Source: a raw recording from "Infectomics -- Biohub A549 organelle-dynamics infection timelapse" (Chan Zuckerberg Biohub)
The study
Live A549 human lung adenocarcinoma cells carrying a fluorescent organelle reporter were imaged in 3D over time on Mantis, a label-free and light-sheet microscope, to follow organelles in uninfected, Zika-infected and dengue-infected cells. With this marker there are 12 uninfected, 6 Zika and 12 dengue fields.

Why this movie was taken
It is one field of the dengue condition (MOI 5), well C2, in a systematic collection; it was not chosen for what it shows. Top panel: light-sheet fluorescence, green = G3BP1, a cytosolic protein that can gather in stress granules. A viral sensor (magenta) is listed, but this well shows only background there, so no channel reports which cells are infected. Bottom panel: label-free phase of the same field, one plane. 44 frames, 27.6 min apart, from 4 h to 23.8 h after infection (taking the archive's 'hours post perturbation' as the first frame); 0.183 µm per pixel. Fluorescence is a projection that may not span the whole cell depth, shown at gamma 0.7 with fixed contrast; the brightest parts can saturate. Bleaching, drift and focus are uncorrected. Other fields of this well may overlap it.

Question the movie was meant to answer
Does the distribution of G3BP1, or the appearance of the cells, change over time after dengue virus is added, and if so when and in which cells?

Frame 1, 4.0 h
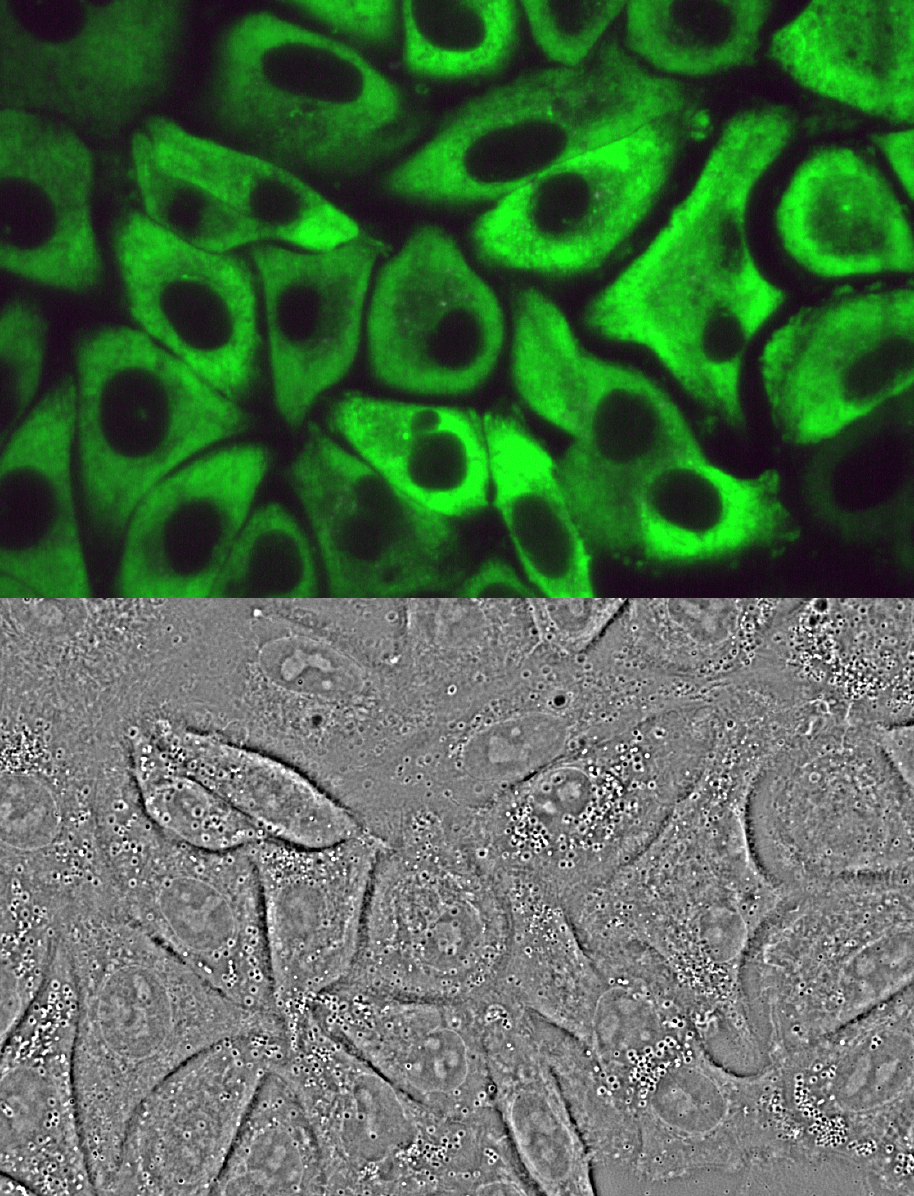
These are A549 lung epithelial cells in a nearly confluent sheet, each carrying fluorescent G3BP1, an RNA-binding protein of the cytosol. In other work, when stress kinases such as PKR stall translation initiation, mRNAs released from ribosomes bind G3BP1 and condense with it into stress granules. Dengue, a positive-strand RNA virus that replicates on remodelled ER, makes double-stranded RNA that PKR can sense, yet it often suppresses these granules (PMC5225315), and dengue's noncoding RNA can bind G3BP1 (PMC4081823). The experiment therefore asks whether G3BP1 condenses, stays dispersed or changes in amount as infection proceeds.

At 4 h, G3BP1 is diffuse through the cytoplasm and excluded from the nuclei, as expected of unstressed cells. A few cells hold isolated faint specks, too sparse to call a stress-granule response. Brightness differs severalfold between neighbours, probably through reporter expression and cell thickness. One bright cell has a round G3BP1-free compartment beside its nucleus; phase shows no vacuole there, so a micronucleus or nuclear lobe is more likely. Phase shows intact nuclei with prominent nucleoli and, in some cells, clusters of refractile granules, probably lipid droplets or lysosome-related vesicles. The cells are spread and look healthy. Viral entry and first translation are probably under way, but nothing here identifies an infected cell.

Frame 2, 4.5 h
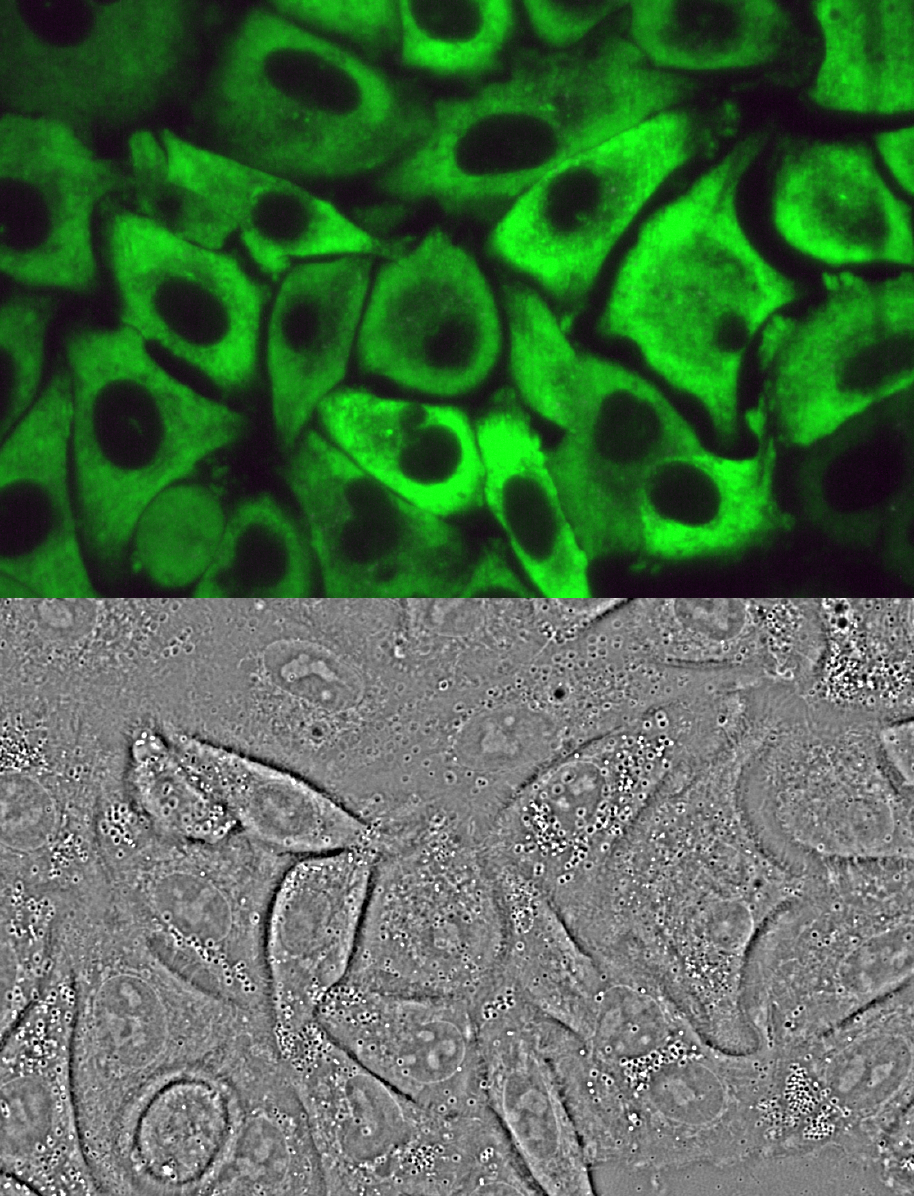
One cell near the lower left has rounded up and lost its nuclear boundary, most likely entering mitosis. At 4.0 h it was spread, with a G3BP1-free nucleus. Now it is a compact sphere with a strong phase edge, and G3BP1 fills its interior. Nuclear envelope breakdown would let the cytosolic protein mix into the former nuclear space, while loosened adhesions and cortical actomyosin tension round the cell. Its smooth, unblebbed outline argues against apoptosis, but only division in later frames would settle it. Dengue need not be involved, since A549 cells cycle rapidly.

Elsewhere G3BP1 stays diffuse and cytoplasmic, with no wave of condensation. The bright cell keeps one small speck, so that isolated focus has lasted about half an hour, while its small G3BP1-free compartment now touches the nucleus and looks less distinct, as a micronucleus or nuclear lobe shifting in depth would. Other cells mainly change shape and slide along one another, as motile, healthy epithelial cells do.

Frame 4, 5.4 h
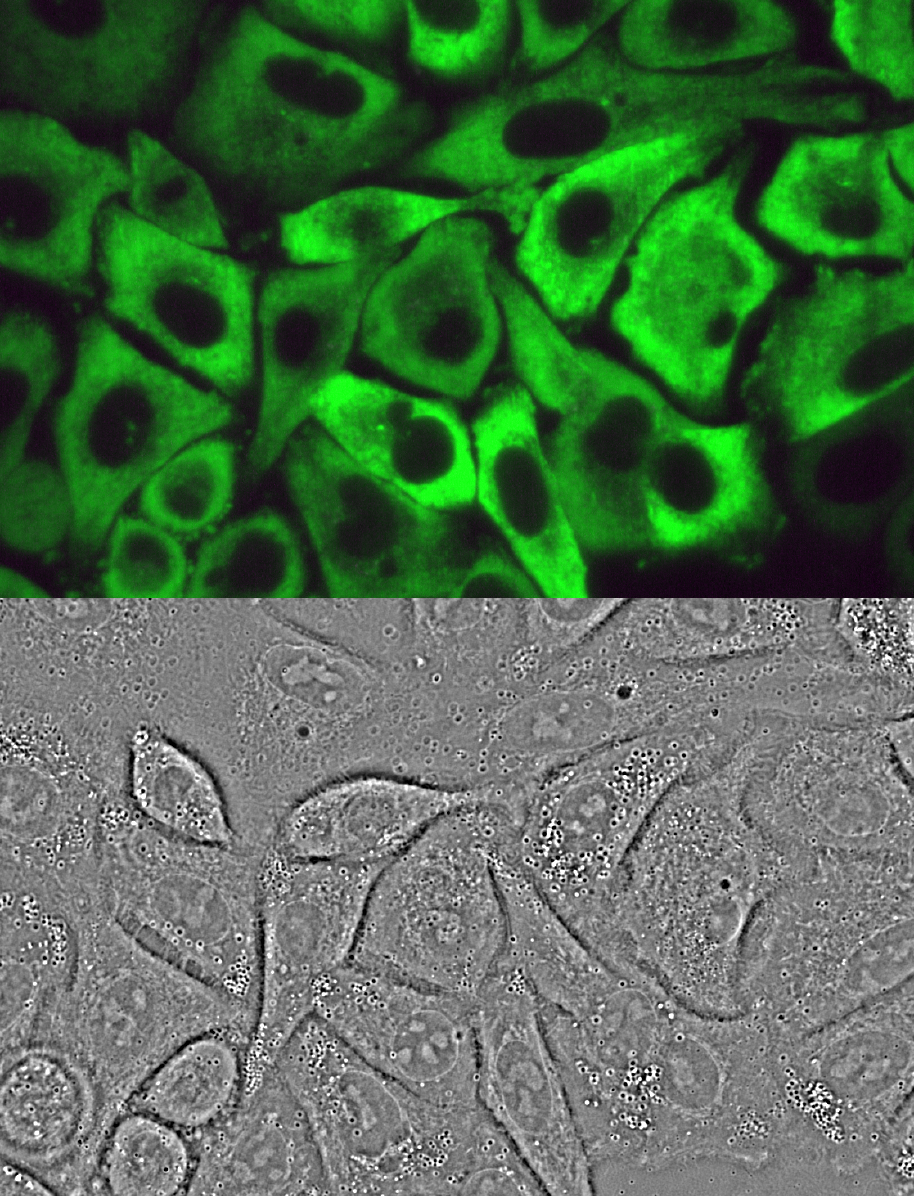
The rounded cell at lower left has divided, confirming mitosis. By 4.9 h two small daughters lie side by side, and at 5.4 h each has a G3BP1-poor nucleus. Rebuilt envelopes evidently exclude G3BP1 again, while the daughters remain compact with strong phase edges, having only begun to respread. Next to them, a second cell has rounded between 4.9 and 5.4 h; G3BP1 fills its former nuclear space, so it is probably entering mitosis too. Cell cycling therefore continues in this field, though neither cell's infection status is known.

The sheet is also motile: two spindle-shaped neighbours at upper left part, one gliding away and extending a thin process, and the large bright cell at right retracts its pointed lower end.

G3BP1 stays diffuse in the other cells. The bright cell keeps its single speck without adding more, arguing against a spreading stress response. The G3BP1-free compartment beside its nucleus also persists, so its earlier fading was probably a shift in depth.

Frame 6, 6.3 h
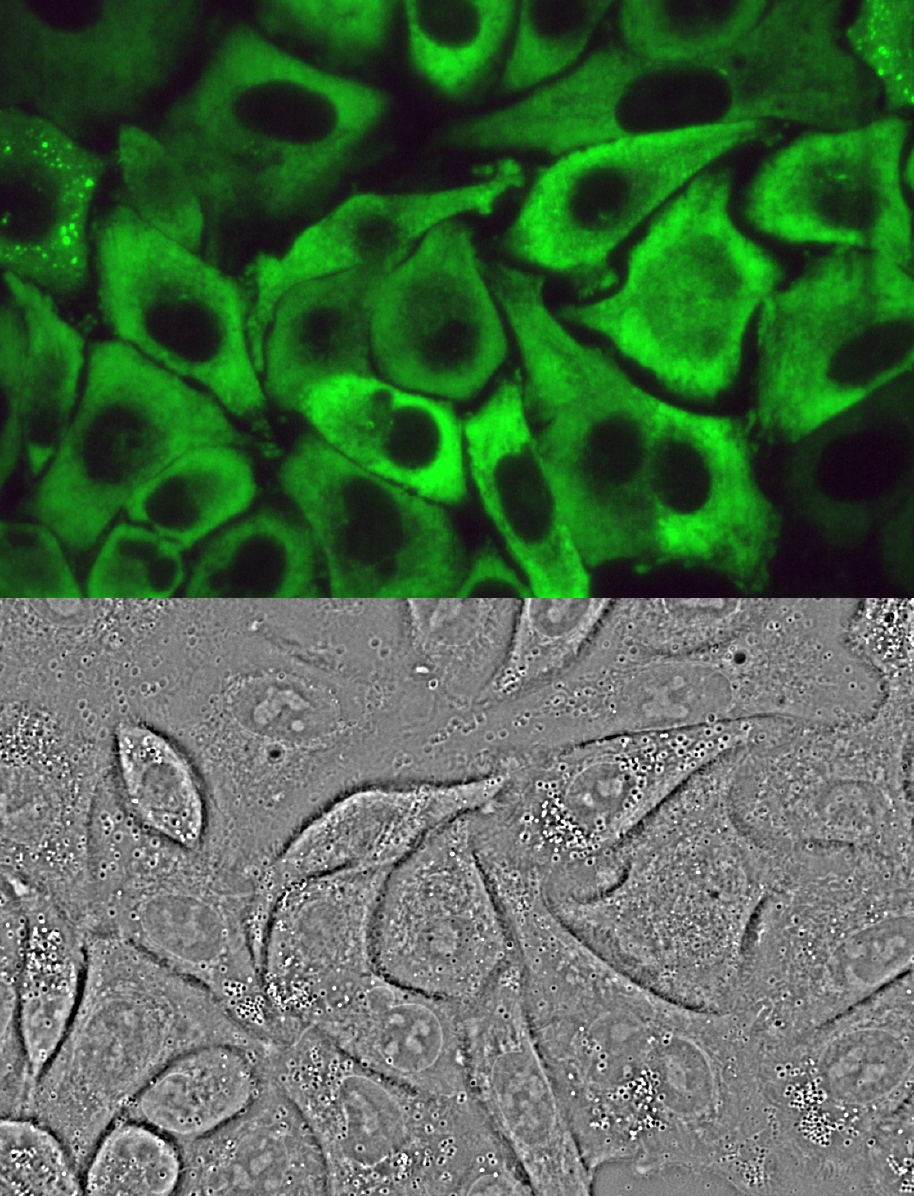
Two cells have condensed G3BP1 into many cytoplasmic foci, probably stress granules. The left-edge cell was diffuse at 5.4 h, carried numerous specks by 5.8 h and has brighter ones now. Its dispersed G3BP1 looks dimmer while its neighbours' does not, consistent with recruitment from the cytosol rather than new synthesis. It remains spread in phase, so this is not obviously death. A cell at the upper right corner followed by 6.3 h.

Both switched within about one or two frames, as expected of cooperative condensation on untranslated mRNA. PKR sensing dengue double-stranded RNA could be the trigger, but other stress could do the same, and neither cell's infection status is known. The cells between them stay diffuse, so the response is cell-by-cell, not a wave. The bright cell's speck has faded, suggesting it did not seed a response, and phase now outlines its G3BP1-free compartment as a bud on the nuclear rim, supporting a nuclear lobe.

The earlier daughters are respreading. The second rounded cell has also divided: by 5.8 h two smaller cells with returning nuclei and crowded refractile granules replace the sphere.

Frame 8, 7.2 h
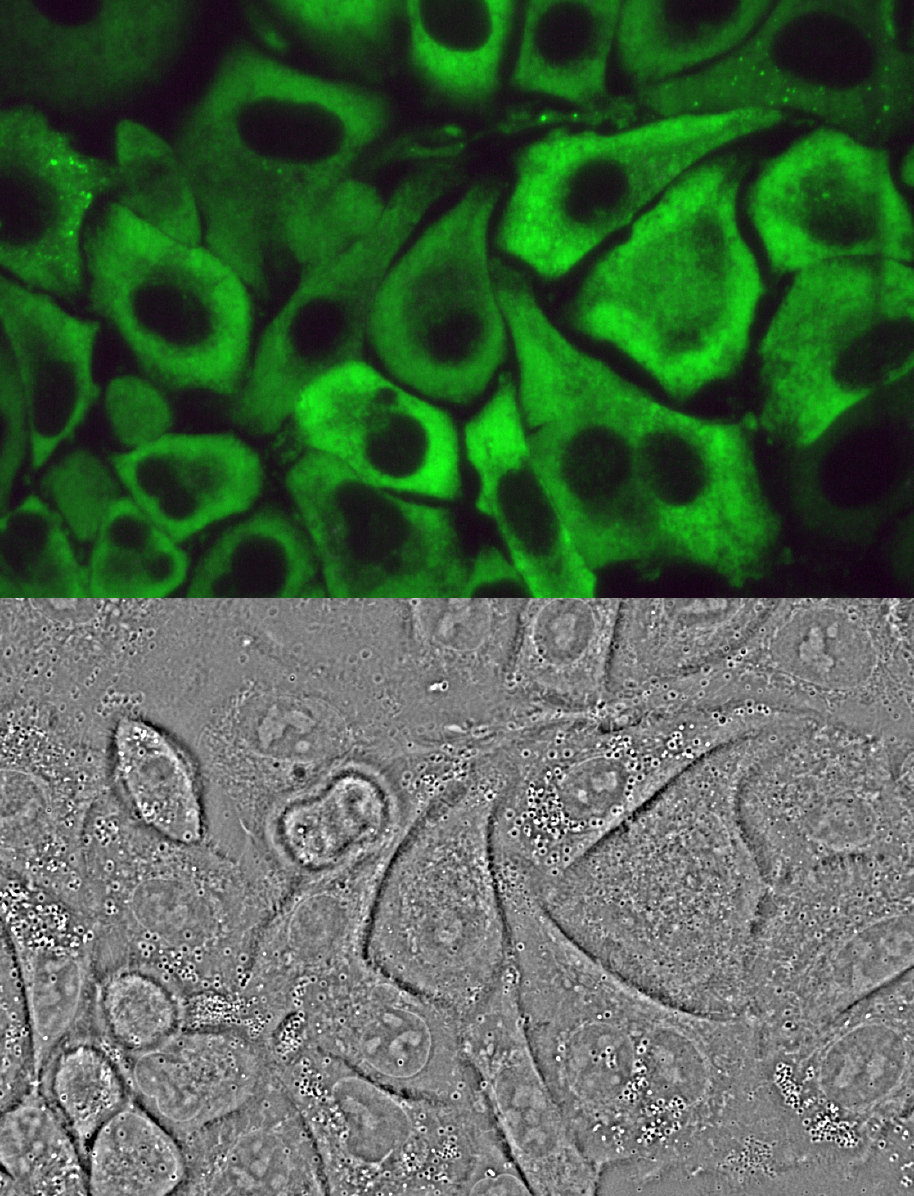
Two more cells have divided, and the G3BP1 response is shifting between cells. The broad cell at lower left and the spindle-shaped cell near the centre were spread with G3BP1-poor nuclei at 6.3 h. Both were spheres filled with diffuse G3BP1 at 6.8 h. By 7.2 h the first is two compact daughters, and the second is pinched at its middle, with a furrow typical of cytokinesis. Division therefore remains brisk after virus addition, and neither cell formed visible granules.

The left-edge cell kept bright foci at 6.8 h, but they are now smaller and dimmer. Its granules may be dissolving as translation resumes, although a shift in depth could look similar. Meanwhile the large, dim cell at upper right, diffuse as it migrated toward the corner, now carries scattered fine specks, probably a third and weaker condensation. The earlier granule-bearing corner cell has left view, so its outcome is unknown. Most other cells stay diffuse, so the response remains sporadic, with no evidence tying it to infection.

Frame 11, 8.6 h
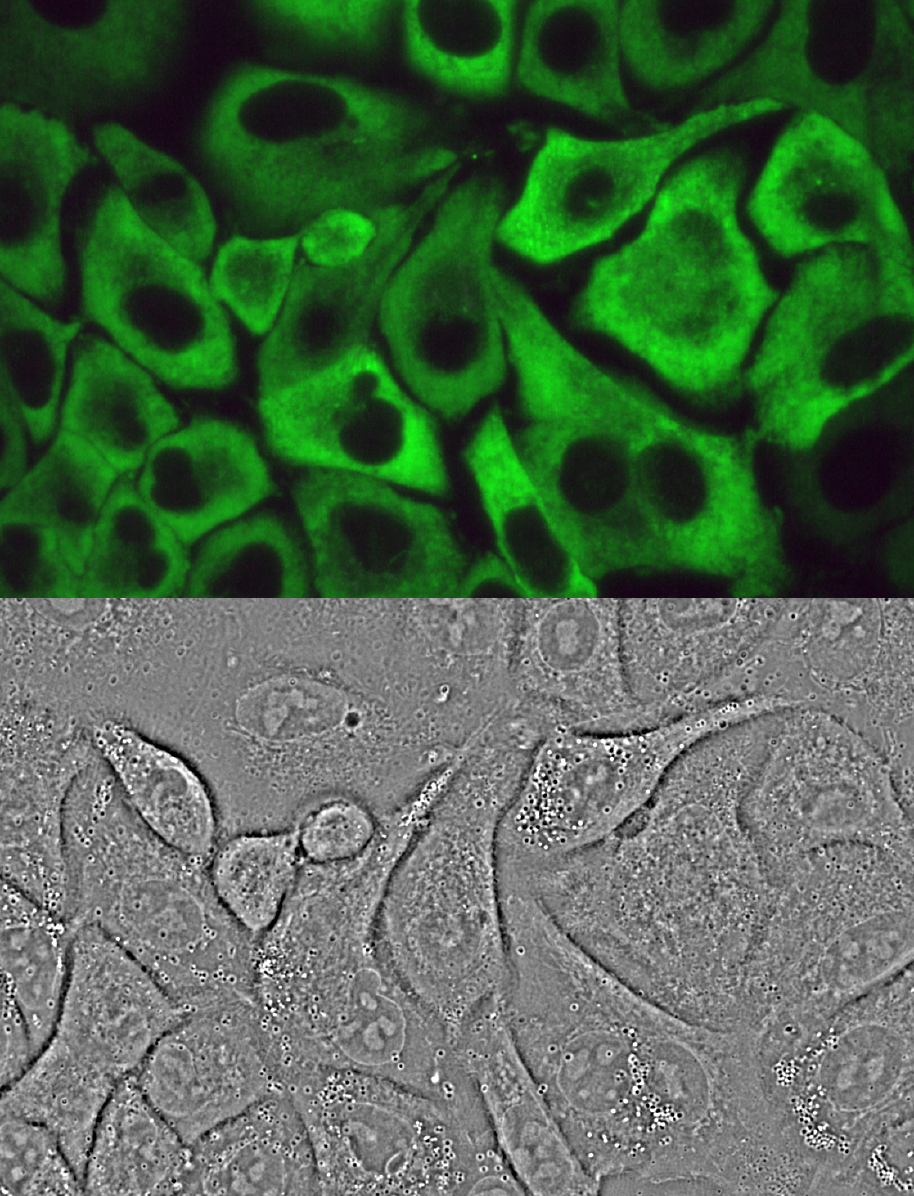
The G3BP1 condensations have reversed. The left-edge cell's foci were gone by 7.7 h, about two hours after they appeared, and its cytoplasm is now evenly filled, as if granules had dissolved and returned G3BP1 to the cytosol. The dim upper-right cell still had specks at 7.7 h but is diffuse at 8.6 h, although it has also moved. Losing foci while staying spread suggests transient stress, probably with translation resuming; granule suppression by dengue could look the same. Isolated specks remain, without a field-wide response.

The pinched central cell had separated into two daughters by 7.7 h. One has flattened into a triangle while its sister remains nearly round, so the two are re-adhering at different rates. The lower-left daughters spread faster, rejoining the sheet with G3BP1-poor nuclei.

In the bright cell, the G3BP1-free compartment still abuts the nucleus, whose rim bulges in phase, so a nuclear lobe or attached micronucleus remains likely.

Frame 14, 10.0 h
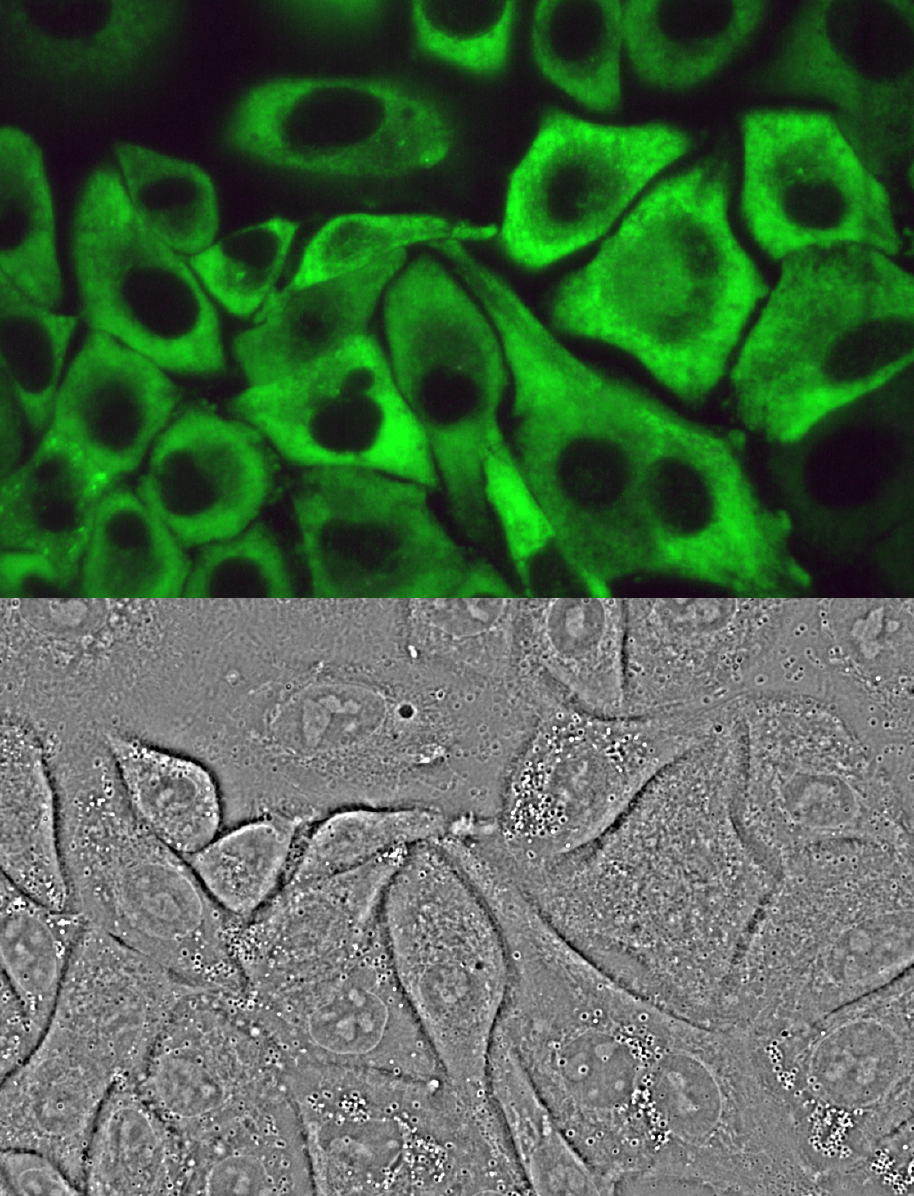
One more cell has condensed its G3BP1: a cell in the lower-left cluster was essentially diffuse at 9.5 h and holds many bright cytoplasmic foci by 10.0 h. It remains spread in phase, and its immediate neighbours stay diffuse. Such fast, synchronous assembly again suggests stress granules, as when mRNAs leave stalled ribosomes. Dengue RNA sensing could be the trigger, but so could unrelated stress, and a lone cell does not establish a rising response.

The two central daughters are respreading by different routes. The rounder one becomes teardrop-shaped by 9.1 h and spindle-shaped by 9.5 h, with a thin process reaching by 10.0 h toward the bright cell packed with refractile granules. Its triangular sister rounds up again around 9.5 h, then spreads with a distinct G3BP1-poor nucleus, so its first adhesions were probably unstable. That sister carries a few specks.

The bright cell with refractile granules, whose G3BP1 is diffuse, retracts its long tail by 9.1 h, showing continued actomyosin-driven motility. The lobed G3BP1-free compartment persists beside the nucleus in the other bright cell.

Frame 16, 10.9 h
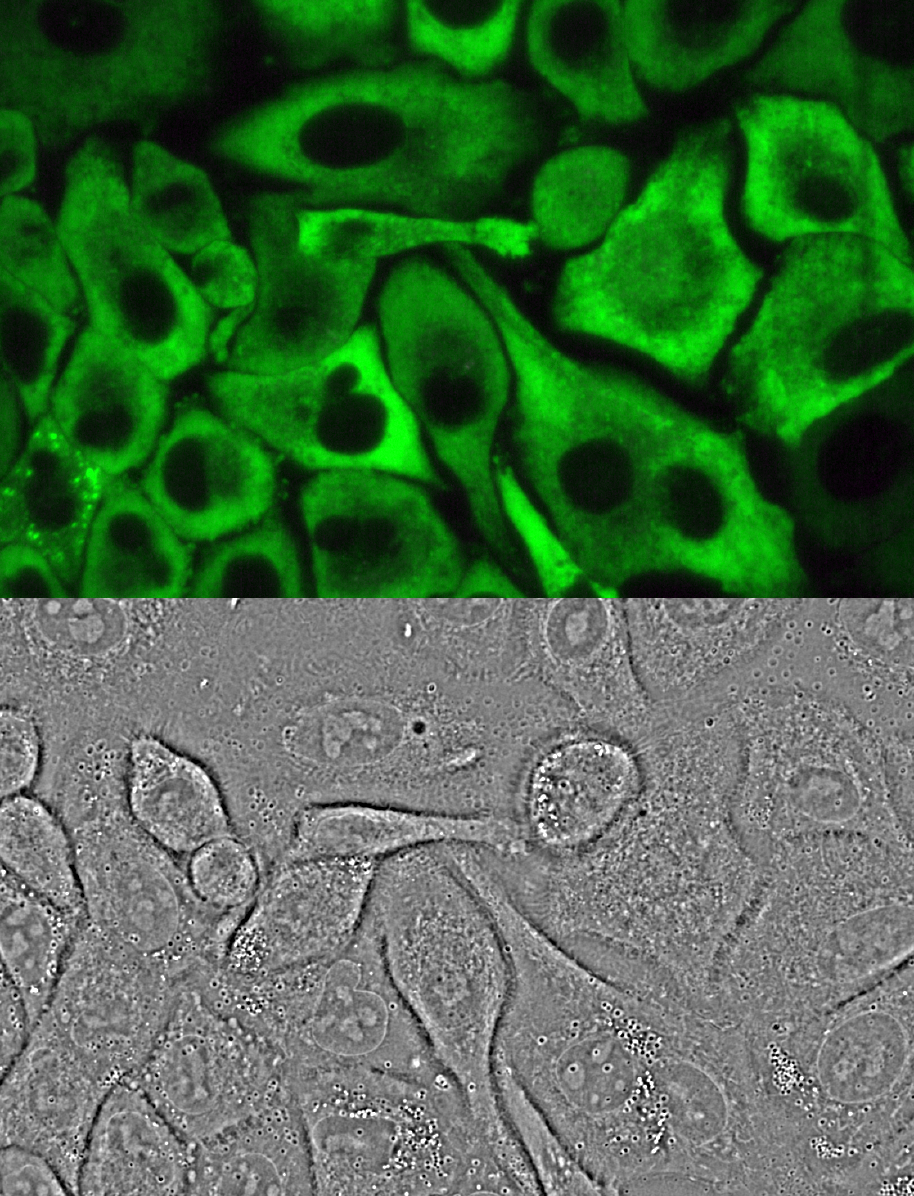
The bright cell packed with refractile granules is probably entering mitosis. It is still spread, with a G3BP1-poor nucleus, at 10.4 h, but by 10.9 h it is a compact sphere, with G3BP1 filling the former nuclear space and the granules crowded toward its edge. As in the earlier divisions, G3BP1 stays diffuse; the smooth outline argues against apoptosis, though daughters are needed to confirm it.

The left-edge cell, whose G3BP1 foci came and went between 5.8 and 7.7 h, also divides: it rounds by 10.4 h, with G3BP1 throughout, and is two daughters by 10.9 h. Transient condensation therefore did not stop this cell from cycling, as expected of a stress it recovered from.

The lower-left cell keeps its G3BP1 foci for about an hour, and they now look brighter and better separated. This fits stress granules maturing or fusing while translation stays repressed, though a change in depth could also sharpen them. Its neighbours remain diffuse, so the response is still confined to one cell.

The two central daughters diverge further. The spindle-shaped one widens its thin process into a broad, ruffled front touching the rounded cell, as a polarised migrating cell would. Its sister rounds again, leaving a thin tail, probably through weak adhesion, since another mitosis about three hours after birth is unlikely; early death remains possible.

